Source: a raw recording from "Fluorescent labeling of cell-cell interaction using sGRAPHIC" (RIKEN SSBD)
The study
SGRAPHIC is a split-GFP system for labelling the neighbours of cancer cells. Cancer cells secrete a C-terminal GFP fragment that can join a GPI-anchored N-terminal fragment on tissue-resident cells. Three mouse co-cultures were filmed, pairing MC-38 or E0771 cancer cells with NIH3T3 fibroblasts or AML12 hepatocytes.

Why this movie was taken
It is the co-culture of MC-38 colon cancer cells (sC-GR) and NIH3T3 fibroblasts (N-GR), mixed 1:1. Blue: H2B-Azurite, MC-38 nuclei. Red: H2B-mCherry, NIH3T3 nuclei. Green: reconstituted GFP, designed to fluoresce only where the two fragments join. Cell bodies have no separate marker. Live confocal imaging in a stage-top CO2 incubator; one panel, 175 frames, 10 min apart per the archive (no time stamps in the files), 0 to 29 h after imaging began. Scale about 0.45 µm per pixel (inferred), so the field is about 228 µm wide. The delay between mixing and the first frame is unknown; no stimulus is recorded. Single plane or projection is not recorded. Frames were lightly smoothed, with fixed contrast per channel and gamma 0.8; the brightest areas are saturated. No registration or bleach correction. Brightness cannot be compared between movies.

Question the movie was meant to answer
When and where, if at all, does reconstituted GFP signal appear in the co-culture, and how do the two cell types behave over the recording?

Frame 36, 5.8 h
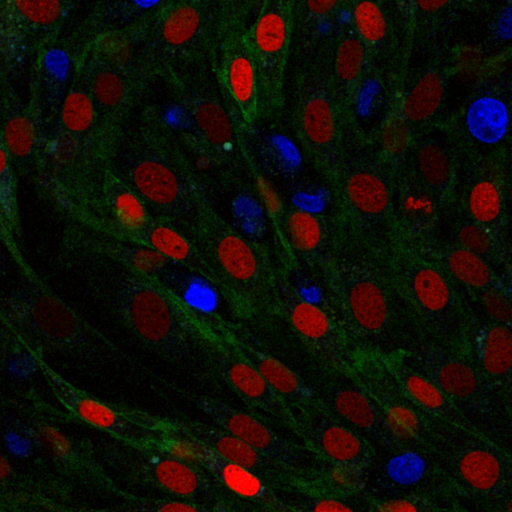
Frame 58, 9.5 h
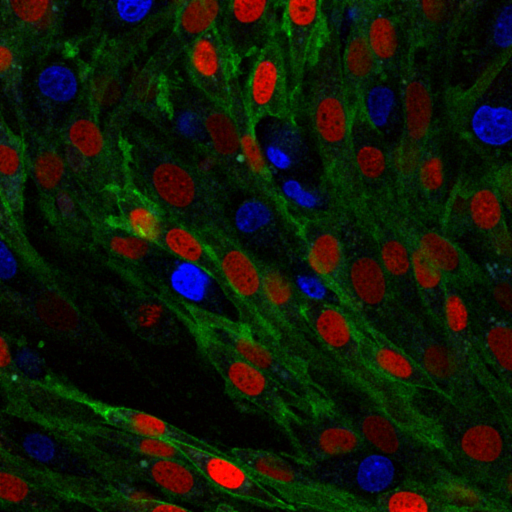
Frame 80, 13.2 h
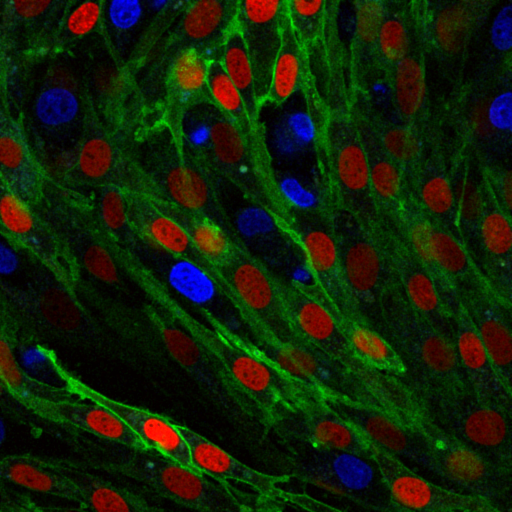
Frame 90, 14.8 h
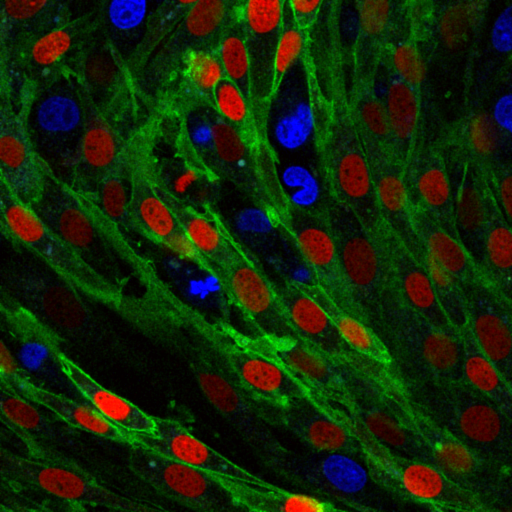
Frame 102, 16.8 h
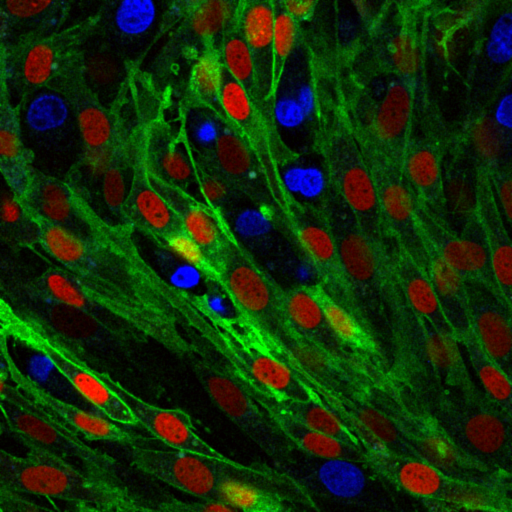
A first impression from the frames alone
Daughter fibroblast nuclei become teardrops with tips facing each other, a possible persistent chromatin bridge. Seen: after anaphase the lower-right daughter is not a smooth oval. From 10.7 h it has a tapered tip pointing back toward its sister, sharpest at 11.5-12.3 h. At 13.2 h the sister also tapers, on the side facing the first. The nuclei are by then tens of micrometres apart, and the chromatin sets looked unequal at 9.8 h. Known: unresolved anaphase bridges can last for hours in interphase and pull daughter nuclei into points. Inference: a bridge too thin and dim for this H2B signal links the sisters. The notes record only the division and separation. Ordinary elongation along the migration axis, or drag from a cell tail, is the main alternative.

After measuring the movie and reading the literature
Chromatin threads point between two newly divided nuclei
After one mouse fibroblast divided, thin histone-tagged threads stretched from its two daughter nuclei toward each other for about three hours, most likely chromosomes that had not fully separated, although the middle of the connection was never visible.

What cannot be shown comes first. The middle of the supposed bridge is dark even after averaging twelve frames, there is no DNA or envelope stain, and no z-stack. A continuous bridge, and tension on the nuclei, remain inferences.

What is seen is a chromatin connection, or its remains, in one sister pair: 1 of 3 filmed fibroblast divisions that I followed at high gain. At anaphase, frames 58-59, one chromatin mass already has a spur toward the other. By frame 63 both daughters have facing stubs, and at frames 68-80 straight red threads leave one or both nuclei. In 18 of 18 frames from 63 to 80 the ridge on the joining line (p90 8.9-18.6) exceeds parallel lines (up to 2.7) and a thread-free sister pair (up to 6.7). On the upper side the red excess persists when green is negative and blue is nil, so green bleed-through does not explain it; on the lower side a green-labelled neighbour makes the colour test mixed.

Several measures did not help. Shape skewness failed. A tail-direction search pointed to the sister in most frames, but it also did so for the thread-free pair (17 of 30 within 20 degrees), so I do not count it. The pause in separation at 40 um also occurs without a thread, near 45 um. After frame 80 the signal overlaps the control. The proposed unequal chromatin sets are not supported (ratio 0.96).

Could processing have made it? The paper's time-lapse images are maximum projections, so overlap with another cell is possible in one frame, but the threads start at the nuclei and follow them for hours. Light smoothing widens a thread and does not create one. The red stretch used here only raises what is in the file. Projection makes a simple focus gap less likely without excluding it.

At frames 80-82 the nuclei separate from 50 to 69 um and the lower thread thins to a fragment: release, or stretching beyond visibility, since stretched bridges lose histones (PMC7347108).

The E0771 movie has one weaker case of unknown ancestry. Nothing links either to cancer cells. Persistent interphase bridges and nuclei elongated by them are known (PMC7347108, PMC12528419); the source-paper passages do not mention this event. This is an uninduced example of known biology in NIH3T3.

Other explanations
1. Bridge torn in mitosis or soon after, leaving two facing tails: about 30%, included in the 90% above. For: dark middle throughout; PMC8505897 reports that mitotic gaps often carry break markers. Against: tails still straight and facing, and lengthened between frames 67 and 72.
2. Elongation along the migration axis or drag by a cell tail without chromatin: about 6%. For: the pause at 40 um is no proof of tethering (a thread-free pair stopped near 45 um), and the angle test scored ordinary nuclear ends as highly. Against: thin red threads beyond the nucleus, spur at anaphase.
3. Cytoplasmic streak, green bleed-through, smoothing or projection overlap: about 4%. Against: A-side red excess persists at 2 time points with negative green (frames 77, 78); blue absent; threads start at the nuclei and follow them.
4. Effect of MC-38 cells: untested, no monoculture.

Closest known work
Nearest: PMC7347108 (Umbreit 2020, opened): chromosome bridges persist into interphase (median about 10 h), extend as cells migrate (about 150 um), break by actomyosin force, and histone reporters fade on stretching. Same: persistence, extension, thinning. Differs: deliberately induced bridges, RPE-1 among the cells, GFP-BAF reporter; here uninduced, mouse NIH3T3, H2B.
PMC12528419 (opened): nuclei with intact bridges are elongated parallel to the bridge and under LINC-dependent tension. Differs: human cells in cytokinesis.
PMC8505897 (opened): gaps in mitotic bridges often carry break markers.
PMC2851613 (not opened, abstract): buds and micronuclei from bridges in H2B-GFP HeLa.
Left as new: only an uninduced example in this cell line and movie.

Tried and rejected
Angular tail search, added for this check: the strongest outward ridge faced the sister within 11 degrees in 14 of 18 frames for A and 15 of 18 for B (frames 63-80), and 7 and 9 of 13 after frame 80 (counted from the printed values; its summary line crashed). But the same test on the thread-free pair faced the sister within 20 degrees in 17 of 30, with scores up to 15.4, and 13% of 188 control nuclei scored 6 or more. High-gain views show no thread there, so it responds to rounded nuclear ends or rim glow; not used as support.
Skewness: uninformative. Automatic tail detector (checks failed, 24, 28): too many streaks, leads only. Separation plateau as proof of a tether: rejected. E0771 frames 105-113: broad cytoplasmic process. Averaging to find the middle: nothing.

